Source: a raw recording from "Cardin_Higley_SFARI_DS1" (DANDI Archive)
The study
MeCP2 regulates gene expression; its loss causes Rett syndrome and its excess causes MECP2 duplication syndrome. Widefield calcium imaging was used to compare large-scale neocortical activity in awake, head-fixed control, MeCP2 knock-down and MeCP2 overexpression mice.

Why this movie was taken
It is one of many recordings, not selected for an event. Male mouse 102, CRISPR control group. Dorsal neocortex, both hemispheres from above; the view may be rotated or mirrored. GCaMP (470 nm excitation) brightens with pooled neural activity; each pixel pools many cells. The authors corrected for blood flow, but changes along the midline and rear veins are likely residual blood signal; mottling is noise. Left: fluorescence, fixed contrast, gamma 0.7. Right: dF/F against each pixel's clip mean, smoothed, -3.7% (black) to +2.9% (white). The clip is a 59.7 s excerpt: 200 frames, about 0.3 s apart, each averaging three raw frames, so faster changes are blurred. Every 4th line was used and enlarged by interpolation. No motion or bleaching correction was added. Spatial scale not recorded. No stimulus is listed. The wheel record shows running at varying speed (2 s means 6-36 cm/s) until about 54 s, then 0; the face-movement index is mostly 31-52, then 16-22 from about 54 s.

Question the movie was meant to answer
How does fluorescence vary across the dorsal cortex over time, and does it vary with running or face movement?

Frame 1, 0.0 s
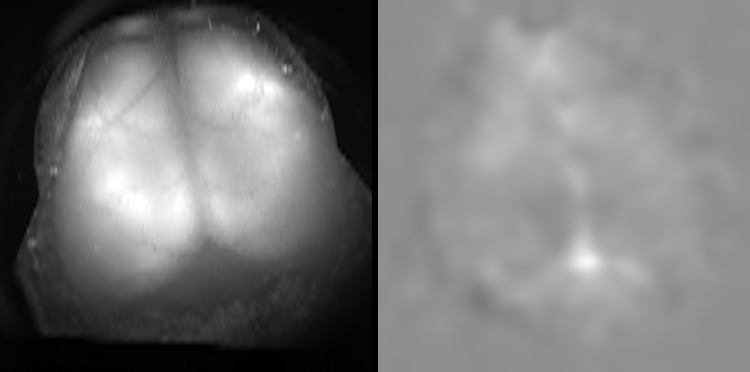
The dorsal neocortex of an awake, running mouse is filmed from above, its two hemispheres divided by the midline, under which the superior sagittal sinus drains blood backward to meet the transverse sinuses. In cortical neurons, spiking and synaptic input admit calcium, which binds GCaMP and raises its fluorescence, so each point reports the summed activity of many cells and their processes. From other work, running and facial movement accompany arousal, when acetylcholine and noradrenaline reach the cortex and broadly shift its activity. This control animal, with presumably normal MeCP2, shows how a healthy cortex varies with behaviour, and the halt near 54 s offers a natural contrast.

At this moment most of the cortex sits close to its clip average, with only a faint, patchy elevation in frontal and anterior areas of both hemispheres. Because the mouse runs for most of the clip, that average largely represents the running state. The uneven raw fluorescence probably reflects indicator expression, illumination and overlying vessels more than activity. The strongest relative signal lies where the midline meets the rear veins and extends along one venous branch, so it is probably residual blood-volume or oxygenation signal rather than neurons firing.

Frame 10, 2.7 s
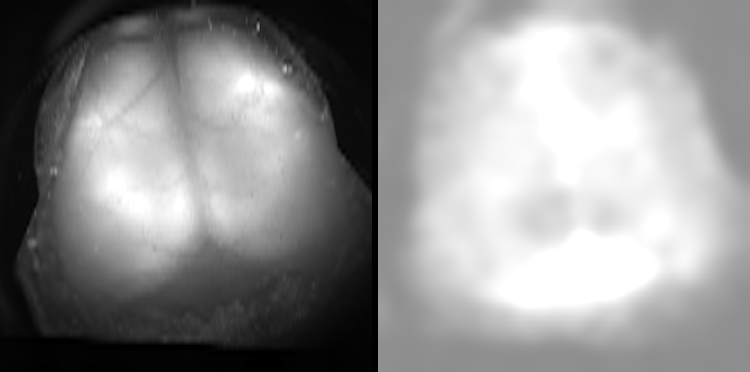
The cortex swings up, back and up again within three seconds while the mouse keeps running, so running alone does not set its level. At 0.9 s GCaMP rises first in the frontal and anterior cortex of both hemispheres; by 1.2 s the rise has spread backward, by 1.8 to 2.1 s it has largely subsided, and between 2.4 and 2.7 s nearly the whole dorsal cortex brightens by 2% or more. Paired patches beside the posterior midline, probably retrosplenial cortex, rise least. Such bilateral waves could reflect shared cortical, thalamic or neuromodulatory drive. A mid-posterior spot in one hemisphere, possibly somatosensory or parietal cortex, does not fall with the first wave: it stays about 1% up at 2.1 s, when most cortex is back at its mean, so it is probably sustained local activity.

However, the region over the rear veins swings most, from a deep trough at 0.6 s to saturation at 1.2 s and again at 2.7 s. Blood carries no GCaMP, so residual changes in blood volume, oxygenation or venous pressure probably contribute, and may inflate the cortical rise too. Surface vessels do not visibly shift, so sideways brain movement is a weak explanation.

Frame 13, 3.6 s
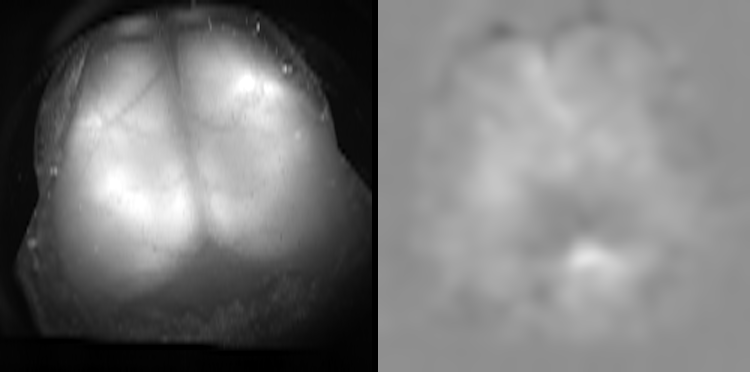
The cortex-wide activation ends within about a second while the wheel record still shows running, so this looks like a brief burst of shared activity rather than a running-sustained plateau. Frontal and anterior cortex fall first: by 3.0 s they have dropped well below their peak while posterior and lateral areas of both hemispheres stay higher. By 3.3 s those areas are fading too, and by 3.6 s most of the cortex is only slightly above its clip average. As synchronous drive weakens, neurons probably pump calcium out and into internal stores, and GCaMP releases its bound calcium, so the visible decay may lag the drop in firing. The probable retrosplenial patches remain lower than their surroundings throughout, consistent with weaker recruitment.

Over the rear veins, the broad saturated area breaks up at 3.0 s, when a bright rim remains along the posterior cortex of one hemisphere, and only a small focus at the venous junction is left by 3.3 s. A drop this fast is quick for ordinary vessel dilation; surface vessels do not visibly shift, so a change in venous pressure or brain height is likelier than sideways movement there.

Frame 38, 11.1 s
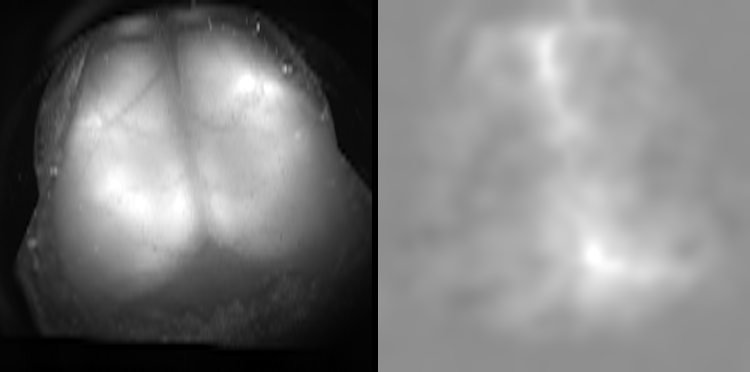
The cortex passes from the cortex-wide burst into regional activations while the wheel is still turning, again separating its level from running alone. A weaker rise at 4.5 s favours posterior and lateral areas, which are at or below their mean by 6.0 s. At 6.3 s frontal and anterior medial cortex brightens by about 2% in both hemispheres, and by 6.6 to 6.9 s the signal has moved back to patches beside the posterior midline, probably retrosplenial cortex. Lateral cortex is low on both sides by 7.2 s. This front-to-back order could reflect activity passing along medial networks, though residual blood signal at the midline could add to it.

From 8.7 to 9.0 s paired posterior areas, probably visual cortex, rise by more than 2% while frontal and lateral cortex stays near average, then fade over about a second. Their paired shape and gradual decay favour neural activity, perhaps driven by self-motion or visual input, although the saturated junction between them adds vascular signal. Surface vessels do not visibly shift, so sideways brain movement is unlikely. The anterior midline and venous junction stay bright at 11.1 s, consistent with slower residual vascular signal. The probable retrosplenial patches now exceed lateral cortex, so their earlier low signal was not a fixed property.

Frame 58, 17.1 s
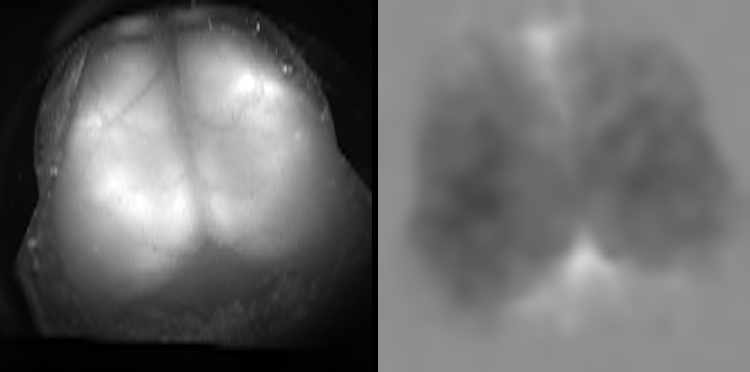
The cortex switches from brief, regional activation to a bilateral low state while the mouse keeps running, so running does not hold its activity up. By 12.0 s most areas are near average. At 13.2 to 13.5 s a patch straddling the posterior midline brightens, probably retrosplenial cortex; at 13.2 s the venous junction has lost its brightness, so simple spillover from the vein is unlikely. At 13.8 to 14.1 s paired posterior areas, probably visual cortex, rise while frontal and lateral cortex falls, repeating more weakly the pattern of 8.7 s. Their paired shape, confined to cortex, favours neural activity. Self-motion or visual input could drive it, but no stimulus is listed.

That pattern has gone by 14.7 s. At 15.3 to 15.6 s frontal and medial cortex of one hemisphere rises by 1 to 1.5%, about twice as much as its partner, probably a brief one-sided activation. Lateral cortex then falls on both sides from 16.2 s, and by 17.1 s nearly all cortex is low, deepest laterally. Shared excitation has probably waned, although uncorrected blood absorption could deepen the drop. The anterior midline is back near its mean or slightly bright and the venous junction stays bright, so both behave separately from cortex.

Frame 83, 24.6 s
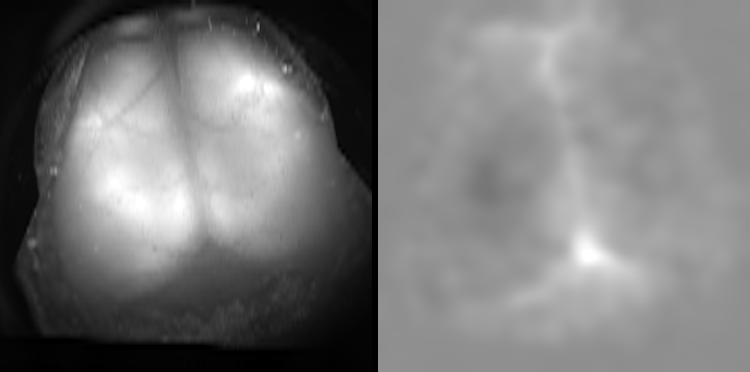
The cortex climbs out of its bilateral low state in steps, returning near its clip average by 24.6 s while the mouse keeps running. Frontal and anterior cortex recovers first at 18.3 to 18.9 s, leaving posterior and lateral areas lower, but by 19.5 s both hemispheres are low again. By 21.9 s most cortex is back near its mean, yet posterior, medial and lateral areas sink once more at 22.8 s while frontal cortex holds near average. By 23.4 s the anterior margin is slightly raised. Front leads rear in each partial recovery, which probably reflects a returning shared excitatory or arousal-related drive that reaches frontal areas before sensory ones; fading blood absorption could also contribute. A mid-lateral patch in one hemisphere remains lowest through 24.6 s, perhaps a locally less active area.

The venous junction breaks from its steady brightness: it is strongly dark at 20.4 s, close to its mean at 21.0 s, when adjoining dark and light edges trace the posterior midline, and bright again by 21.6 s. Such edges suggest a small local change in vessel position or calibre, so the vascular signal there is not simply slow.

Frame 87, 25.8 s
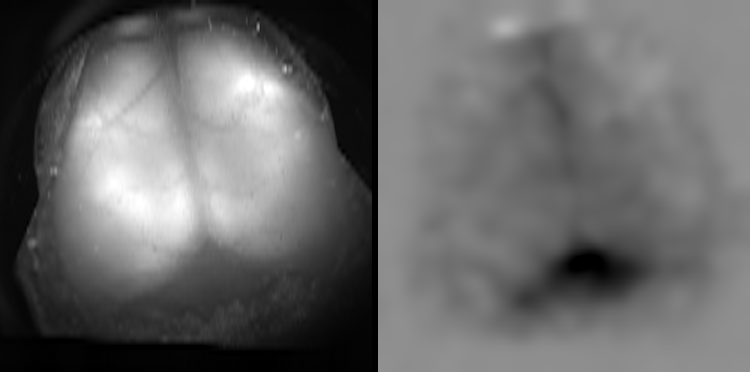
The cortex completes its recovery with a brief, weak bilateral rise, then drops below average within about half a second while the mouse still runs. At 24.9 and 25.2 s both hemispheres lie modestly above their means, and the mid-lateral patch that had stayed low largely blends in, so its reduced activity was temporary. By 25.5 s frontal cortex near the midline has fallen, and by 25.8 s the low state spans most medial cortex on both sides. Shared excitation may have surged and waned.

The rear veins argue for caution. The venous junction goes from saturated high at 24.9 s to saturated low at 25.8 s, and the midline reverses with it, while a small spot at the front margin stays bright. Slow vessel dilation rarely changes so fast. Surface vessels do not visibly shift, so a sideways or front-to-back brain shift is unlikely; a sudden change in venous pressure or brain height fits better. Because cortex falls in step, part of its drop is probably blood absorption rather than reduced firing.

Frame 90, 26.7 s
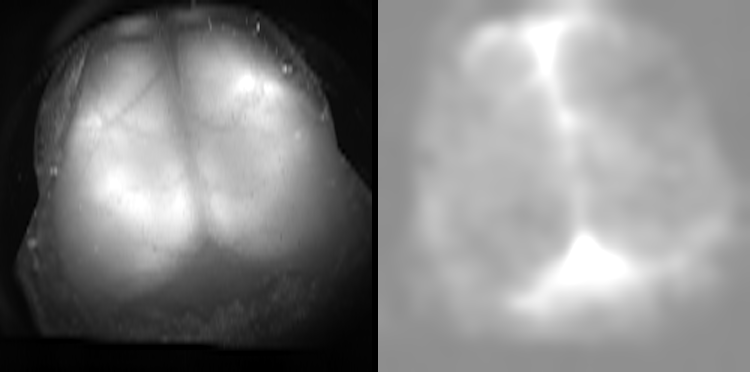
The cortex recovers from its dip, returning close to average by 26.4 s and rising modestly in both hemispheres by 26.7 s while the mouse keeps running. A brief burst of shared excitation could contribute, but this is weak evidence for one. The rise is largest over the anterior midline and the venous junction, where there is little labelled cortex, and is stronger around the lateral margins than across much of the cortical interior. At 26.1 s only thin bright lines trace these vessels, and at 26.4 s they have largely faded, so the final jump takes about one frame.

That is too quick for ordinary blood-volume dilation. The brain may press briefly toward the skull during movement, squeezing blood from the sinuses and reducing absorption, or the blood correction may add error that looms large where baseline fluorescence is low. Front and rear brighten together and surface vessels do not visibly shift, which fits such a pressure or height change better than a sideways slide of the brain.

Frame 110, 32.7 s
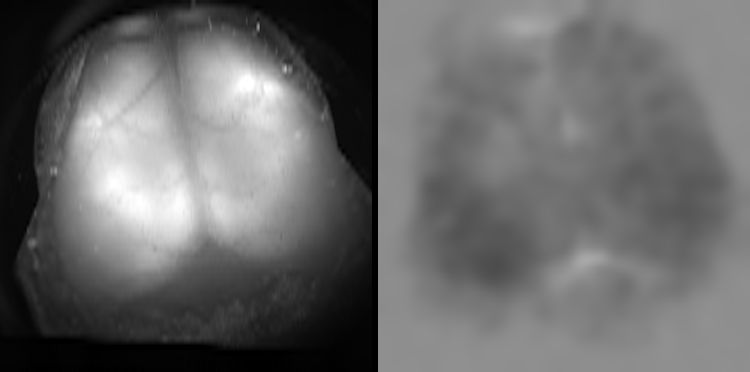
The cortex surges, sinks, redistributes its activity, surges and falls again while the mouse keeps running, so its areas do not simply follow locomotion. The bilateral elevation peaks at 27.0 s, when midline and junction are brightest too, and drains to about average by 27.9 s. At 30.6 s anterior and mid-lateral cortex is low on both sides while posterior cortex, probably visual areas, is raised, a division resembling that at 14.1 s. By 31.2 s this posterior rise is lopsided, about 2% in one hemisphere against 0.7% in the other. Self-motion or visual input might favour these areas, although the bright veins nearby could add signal.

By 31.8 s the rise spans most of both hemispheres, but the posterior area that rose less lags its surroundings, and by 32.7 s it is the lowest as nearly all cortex drops. That regional and one-sided order is hard to explain by one uniform movement or blood change, so neural activity probably contributes. Midline and venous junction brighten along with the surge, however, as at 26.7 s, so blood may inflate its size.

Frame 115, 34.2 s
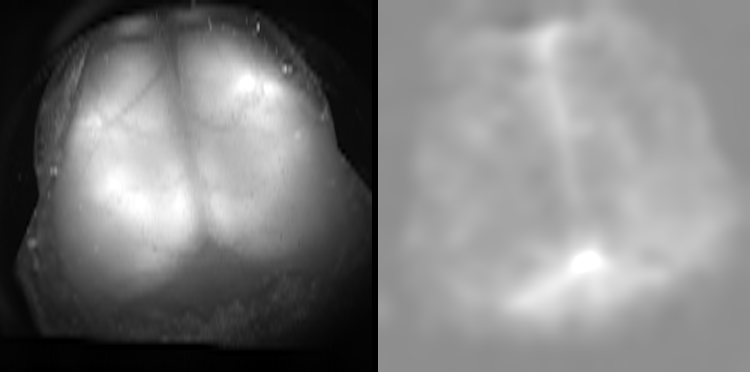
The cortex falls further and rebounds within about 1.5 s while the mouse keeps running, with the sinuses swinging most. By 33.0 s nearly all cortex is low, and the midline sinus and venous junction drop together, the junction to saturation. The trough shrinks by 33.3 s, is gone by 33.6 s, and reverses to bright along the same vessels by 33.9 s. Sinus and junction share one sign and surface vessels hold their place, so a sideways shift fits poorly. Perhaps a bracing movement briefly changed venous pressure, filling then emptying the sinuses, or moved the brain toward and away from the skull. Blood therefore probably deepens the cortical trough, but cortex was already about 1% down at 32.7 s with the junction still near its mean, so reduced shared excitation probably started the fall.

Small mid-posterior patches behave differently: one hemisphere's patch resists the trough at 33.0 s, and patches stand out in both hemispheres at 33.3 and 33.6 s before blending in. Their persistence against the venous swing suggests brief local activity, possibly in somatosensory or parietal cortex. By 34.2 s both hemispheres are modestly raised, more so posterolaterally on one side.

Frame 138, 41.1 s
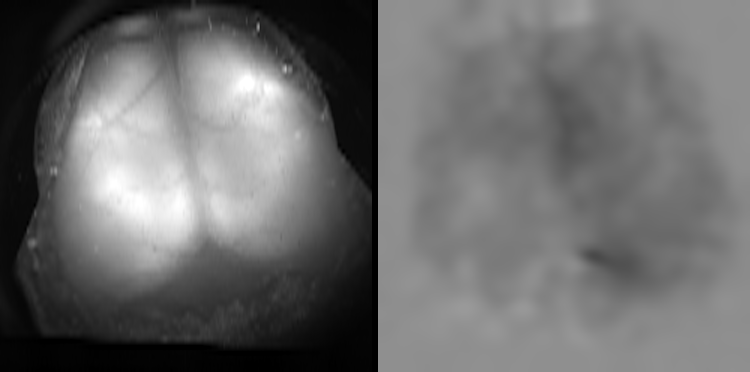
The cortex falls, recovers front-first and falls again while the mouse keeps running, with a brief local activation in between. At 35.4 s both hemispheres are low although the venous junction stays mildly raised, so this fall does not copy the sinus; a drop in shared excitation is more plausible, though blood absorption could add to it. Frontal and anterior areas lead the recovery from 36.3 s, and at the 37.5 s peak they reach about 1.3% against 0.5% posteriorly, an order resembling 18.3 s. That gradient weakens by 38.7 s.

At 39.3 to 39.6 s a mid-posterior patch, possibly somatosensory or parietal cortex, brightens in one hemisphere while the other stays low; by 39.9 s a weaker, more lateral patch joins on the other side. Midline and venous junction are dark at that moment, and opposite signs argue against venous spillover and for local activity, perhaps driven by body or whisker sensation. Running slows to about 11 cm/s after 40 s. By 41.1 s cortex drops within one frame, more in one hemisphere, while midline and junction darken. Surface vessels do not visibly shift, so a sideways movement does not readily explain that asymmetry.

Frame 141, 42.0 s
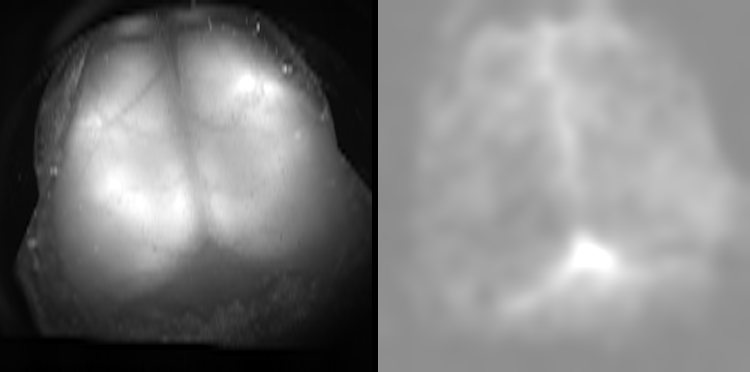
The cortex recovers from its low state and rises modestly in both hemispheres within about a second while the mouse keeps running, in two steps that probably differ in origin. At 41.4 s the venous junction has already flipped from dark to bright, yet most cortex is still low, with frontal cortex nearer average. The cortex then climbs to about its mean by 41.7 s with little further change at the junction, so this step does not simply copy the vein, and returning shared excitation is plausible. The hemisphere that was less depressed at 41.1 s is low laterally at 41.4 s, so that asymmetry was brief.

By 42.0 s midline, junction and a rear venous branch brighten together with cortex, the junction to saturation, as at 26.7 s. Reduced blood absorption therefore probably inflates this final rise. Posterior medial cortex, probably retrosplenial, rises least on one side.

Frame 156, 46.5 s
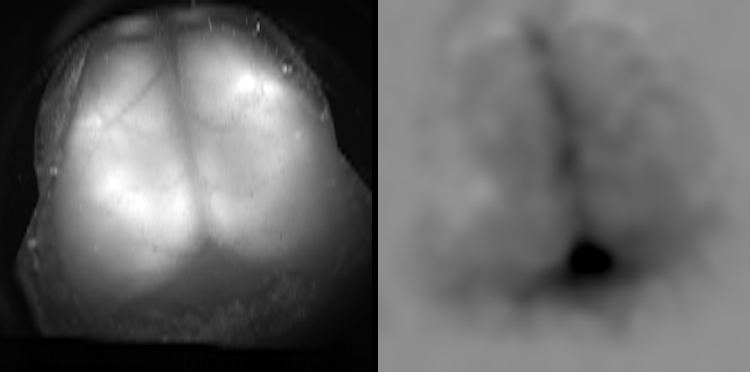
The cortex holds a modest bilateral elevation to 42.6 s, returns to about its mean by 43.2 s, rises again and then falls at 46.5 s, all while the mouse keeps running. At 43.5 s much of the cortical interior is at or just below average although the venous junction stays bright, so this small fall does not copy the vein, and waning shared excitation is plausible. By 43.8 to 44.4 s cortex is raised again. From 44.7 to 45.3 s posterior cortex brightens on both sides by 1 to 1.5%, possibly visual areas, and is fading by 45.6 s. The band merges with bright rear veins, so neural origin is less secure than at 14.1 s.

At 46.2 s cortex has already dropped to about half a percent below its mean while the junction is only slightly dark, so waning excitation may begin this fall too. By 46.5 s the midline sinus and junction are dark together, as at 33.0 s, fitting a change in venous pressure or brain height that probably deepens the drop. A mid-posterior patch in one hemisphere stays near its mean while its surroundings fall, again hinting at local activity that resists the venous swing.

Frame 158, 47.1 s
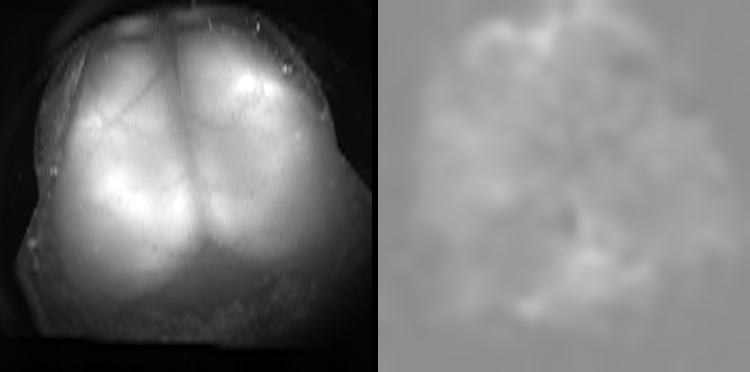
The cortex recovers from its trough within one frame and is modestly raised on both sides by 47.1 s while the mouse keeps running, again in two steps that probably differ in origin. By 46.8 s the midline and venous junction have lost their deep dark signal, leaving only a thin dark-light edge at the junction, and cortex returns to about average with them. Slow vessel dilation rarely resets so fast, so a sudden change in venous pressure or brain height probably explains much of this step.

By 47.1 s lateral and anterior cortex rises further in both hemispheres, while the junction brightens only mildly, unlike at 42.0 s. Renewed shared excitation is therefore plausible, though the bright front margin suggests that non-neural signal still adds. Posterior medial cortex, probably retrosplenial, lags on one side.

The mid-posterior patch leads the recovery in its hemisphere, reaching nearly 1% by 46.8 s. It then holds that level while its surroundings rise to meet it, so it stands out less without having faded. That fits local activity joining a wider rise. It lies near a steep edge of bright baseline fluorescence, but surface vessels do not visibly shift, so movement could explain only a small part of it.

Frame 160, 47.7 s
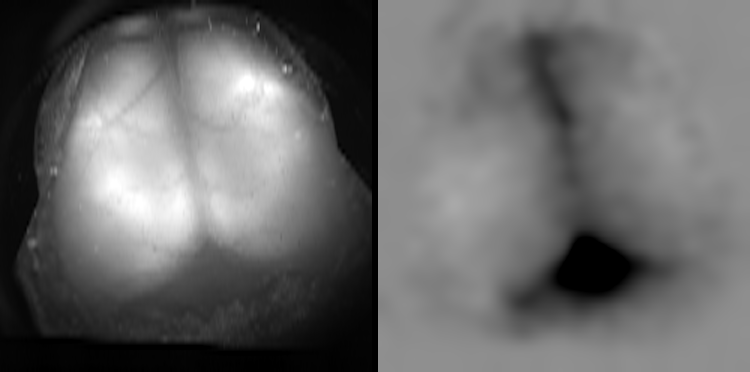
The large veins darken while lateral cortex loses its elevation only slowly, so venous signal and cortical activity come apart. At 47.4 s lateral cortex is still raised on both sides, with only faint dark lines along the anterior midline and the front edge of the venous junction. By 47.7 s the junction is saturated dark and the signal extends along the midline sinus and into rear branches on both sides, with no matching bright edge. This pattern fits sinuses filling with light-absorbing blood, or a change in brain height, better than a sideways shift; a brief rise in venous pressure during running is one possible cause.

Mid-lateral cortex stays slightly above its mean in one hemisphere and close to it in the other, while frontal, medial and posterior medial cortex dips by 0.5 to 1.5%, probably partly from spillover near the sinus and junction. A venous swing this strong thus pulls the cortex beside the large veins down far more than lateral cortex, which makes lateral areas the safer place to read neural activity.

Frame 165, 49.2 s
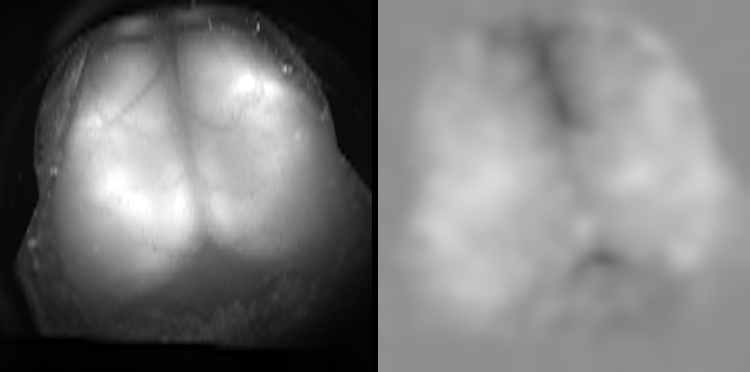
The cortex sags slightly, recovers and climbs into a clear bilateral activation while the mouse keeps running, with the last step the most convincingly neural. From 47.7 to 48.3 s the venous junction stays saturated dark, and lateral cortex loses its earlier elevation, more so in one hemisphere. The junction clears almost completely within one frame by 48.6 s as cortex returns to or just above its mean, so brain movement or released venous pressure probably explains part of that step.

By 48.9 and 49.2 s cortex keeps rising on both sides, although the anterior midline stays dark and a small dark focus reappears at the junction, so the rise does not copy the veins. It is strongest in lateral and mid-lateral cortex, with roughly paired patches, possibly somatosensory or parietal, while frontal medial cortex lags. This order, opposite to the front-first recoveries at 18.3 and 37.8 s, suggests shared excitation that favours sensory areas, perhaps through body or whisker input, though spillover from the dark sinus could exaggerate the frontal lag.

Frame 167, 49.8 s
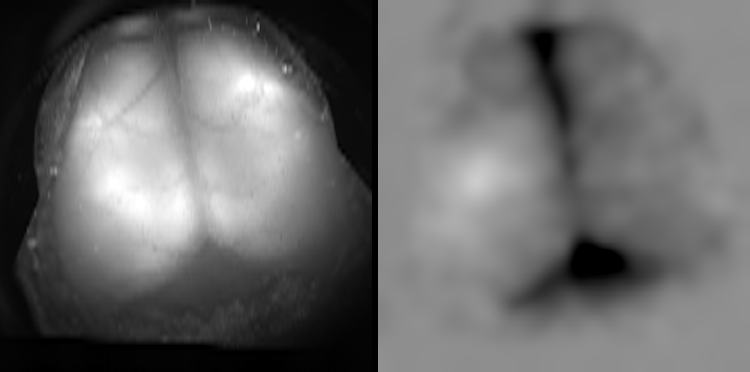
The bilateral activation breaks up within about 0.6 s while the mouse still runs, now slowly, leaving activity concentrated in one hemisphere. By 49.5 s the rise has weakened on both sides, and the paired patch in the other hemisphere has largely blended in. By 49.8 s that hemisphere is below average almost throughout, while the first keeps a mid-posterior focus about 1.4% up, possibly somatosensory or parietal cortex. Shared excitation has probably waned, with local input or recurrent firing, or slower calcium clearance, sustaining the remaining patch.

The sinuses darken progressively: first the anterior midline and venous junction, then nearly the whole midline and a rear branch, with the junction saturated. As at 47.7 s, this fits venous filling or a change in brain height, and it probably deepens the medial fall. It does not readily explain why the hemispheres diverge. The patch overlies a steep baseline-fluorescence edge, but surface vessels do not visibly shift, so sideways movement could explain only a small part of a contrast this large.

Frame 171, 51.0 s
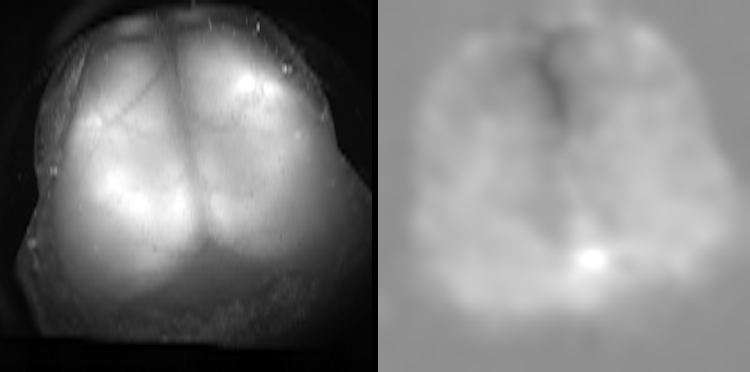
The cortex passes from one-sided activity back to a bilateral rise within about 1.2 s while the mouse still runs slowly. The mid-posterior focus persists at 50.1 s even though the junction has lost about half its darkening, then fades into its surroundings by 50.4 s; the anterior midline stays strongly dark throughout. That independence favours brief local activity, and the gradual loss fits waning firing plus calcium clearance and GCaMP unbinding.

By 50.7 s posterior and lateral cortex rises slightly on both sides while the venous junction is still dark, so renewed shared excitation is plausible. Frontal cortex of the previously active hemisphere lags. By 51.0 s almost all cortex is raised, most strongly posterolaterally, including lateral areas well away from the veins, which supports shared excitation. The junction has meanwhile flipped to saturated bright within one frame and its signal merges with the posterior rise. The anterior midline stays dark, so the sinus is not changing as one; a change in venous pressure or brain height probably inflates this last step, especially at the rear.

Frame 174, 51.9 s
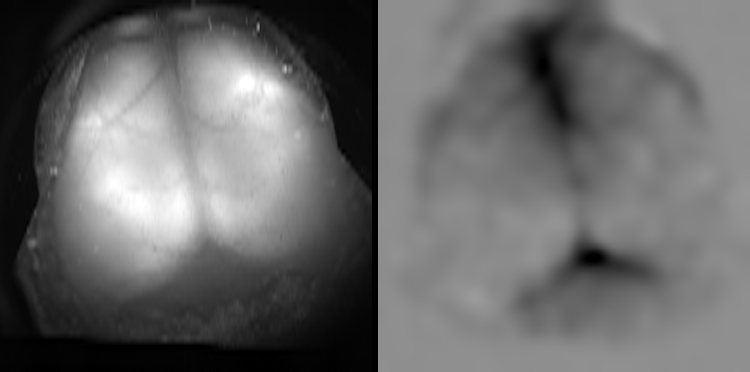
The cortex loses its bilateral activation over about 0.9 s while the mouse keeps running, frontal and anterior areas first. At 51.3 s the venous junction's bright flash has vanished, yet posterior and lateral cortex stays raised on both sides, so the activation is not just spillover from the junction and shared excitation probably sustains it. By 51.6 s most cortex has faded toward its mean, with a weak posterior elevation left, which fits waning drive plus calcium clearance.

By 51.9 s frontal and anterior cortex is below average on both sides while posterior cortex remains near its mean. The anterior midline darkens progressively throughout, consistent with venous filling, and probably deepens the frontal fall. The junction and its rear branches darken abruptly only in the last frame, with a thin dark line along one anterolateral margin, so brain movement or a pressure change probably adds to this step. Posterior cortex near the junction falls least, so the veins do not set cortical level alone.

